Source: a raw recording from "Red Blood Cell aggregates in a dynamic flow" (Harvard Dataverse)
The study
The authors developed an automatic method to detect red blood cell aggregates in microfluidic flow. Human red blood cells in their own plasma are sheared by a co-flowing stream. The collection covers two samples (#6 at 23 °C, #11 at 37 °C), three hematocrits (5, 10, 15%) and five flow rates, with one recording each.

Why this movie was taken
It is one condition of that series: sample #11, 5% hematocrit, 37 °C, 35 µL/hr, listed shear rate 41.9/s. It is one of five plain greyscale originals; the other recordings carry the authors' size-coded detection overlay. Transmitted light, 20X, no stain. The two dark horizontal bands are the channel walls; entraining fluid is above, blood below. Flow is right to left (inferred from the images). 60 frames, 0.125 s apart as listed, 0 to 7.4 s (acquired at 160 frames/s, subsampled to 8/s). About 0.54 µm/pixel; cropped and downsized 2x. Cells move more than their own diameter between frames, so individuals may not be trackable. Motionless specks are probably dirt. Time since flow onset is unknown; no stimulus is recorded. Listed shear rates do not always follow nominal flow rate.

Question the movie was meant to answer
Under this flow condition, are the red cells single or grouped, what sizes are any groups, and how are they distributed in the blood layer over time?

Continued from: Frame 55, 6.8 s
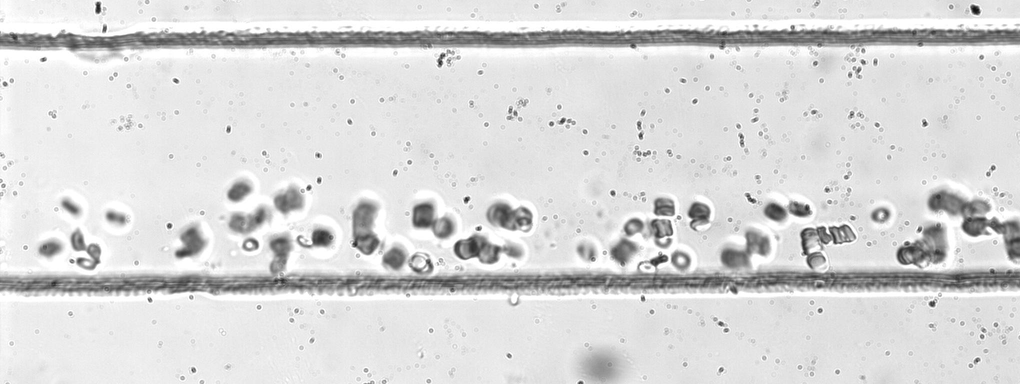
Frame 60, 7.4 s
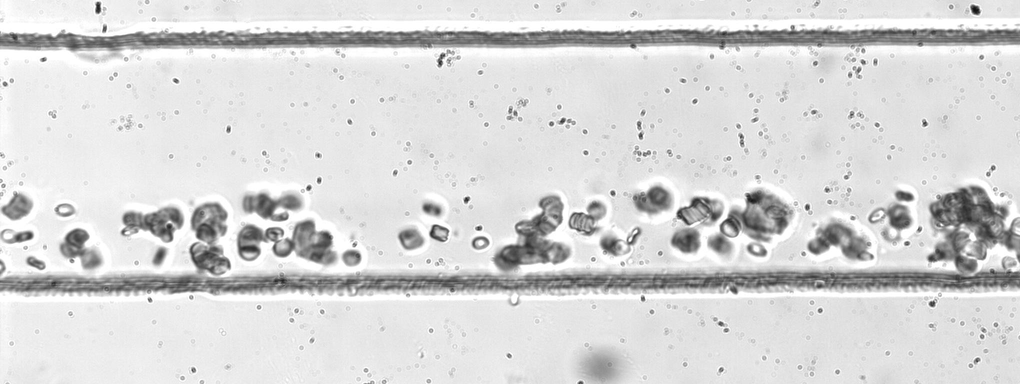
Shear carries the zigzag rouleau past its upright neighbour, so the possible end-to-side branch at 6.8 s was an encounter without lasting attachment. The rouleau, about 20 µm off the wall, starts behind, is slightly ahead by 6.9 s, then leads by roughly 28 and 46 µm. Both stacks probably advance steadily, about 118 and 99 µm per step, with their banding visible: face-to-face bonds survive while the side contact does not.

A dense crowd about 90 µm long travels together from 7.0 to 7.3 s, then by 7.4 s is probably several groups with plasma between them, spread over about 120 µm. Shear may have broken weak links, or overlapping groups may simply have drifted apart.

Another crowd nearly 50 µm tall is now entering, while singles and short stacks persist. Across the movie, aggregation remains substantial but patchy, with no clear trend towards growth or dispersal; the largest outlines often contain several groups.

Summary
Red cells in their own plasma are joined weakly and reversibly, in other work mainly through fibrinogen, while the entraining stream shears them. Here adhesion and shear coexist: the cells stay mostly within about 50 µm of one wall, as singles, banded rouleaux and irregular clumps. From 0.6 to 1.1 s a rouleau about 27 µm long probably turned crosswise, aligned and turned again without losing its banding. Others appeared to bend (3.5–3.8 s, 4.9–5.1 s), suggesting that bonded discs can tilt. Fast groups overtook slow ones, merging outlines (0.1 s, 5.6 s) that later parted at least in part, and a rouleau slid past a neighbour (6.8–7.4 s), while the core of one clump probably held together from 5.8 to 6.3 s. The cells covered about a quarter less of the layer from roughly 2.5 to 4 s than at the start or at 5.4–6.0 s, thinned again at 6.4–6.9 s, and another crowd entered at 7.4 s. These swings mainly reflect supply from upstream. I saw no definite bond forming or breaking, and no trend towards growth or dispersal.

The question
Partly answered. The red cells are both single and grouped at all times. Groups range from pairs and stacks of about 25–30 µm to clumps commonly 30–65 µm long; outlines of 85–110 µm (5.5–5.6 s) often contain several groups overlapping in depth. They are spread unevenly along the blood layer, with cell-poor plasma between them. Singles and short stacks are often near the wall, but groups occur throughout the layer. Frames at 0.0, 0.6, 5.5 and 7.4 s show strong grouping; 2.8 s shows more singles. Outlines above 300 µm² hold roughly 80% of the cell area, no less than in the recordings of this sample listed at 11.1/s and 4.6/s (about 80% and 70%). This fits the authors' companion study, where mean sizes at 5% and 37 °C (159–586 µm² in high-viscosity samples such as #11) varied little with shear [PMC6053157]. Depth overlap is likely: that study used a channel 60 µm deep and a depth of field of 4 µm [PMC6053157]. At the listed calibration face-on discs measure about 10 µm across, so lengths here may be somewhat overstated. True sizes, cell numbers and aggregation or breakup rates remain unresolved because of depth overlap, fast transit and the short record.

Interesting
1. Rouleaux behave as flexible, cohesive rods (0.6–1.1 s, 3.5–3.8 s, 4.9–5.1 s). Face-to-face bonds may let discs tilt or slide without detaching. I am fairly confident of cohesion, moderately of bending. Full-rate tracking while varying shear and fibrinogen would test this.

2. Meetings rarely seem to produce lasting attachment: cells and stacks passed one another at 0.5, 5.8 and 6.8–7.4 s, and the possible docking at 2.8 s stayed unresolved. Contacts may be too brief, or cells may pass at different depths. Confidence that sticking is inefficient is low; depth-resolved imaging could count true contacts and the fraction that bond.

3. Aggregates mostly enter already formed, in uneven waves (1.8, 5.4, 7.4 s). Group size here may therefore record upstream history more than local balance. I am confident of the uneven arrival, moderately of the interpretation. Imaging several positions downstream, after dispersing cells at the inlet, would test it. Local shear should be measured too: my rough 20–25/s comes from cells at mixed depths, whereas the authors took the slope of the velocity profile at mid-depth [PMC6053157], which may be why it is below the listed 41.9/s.

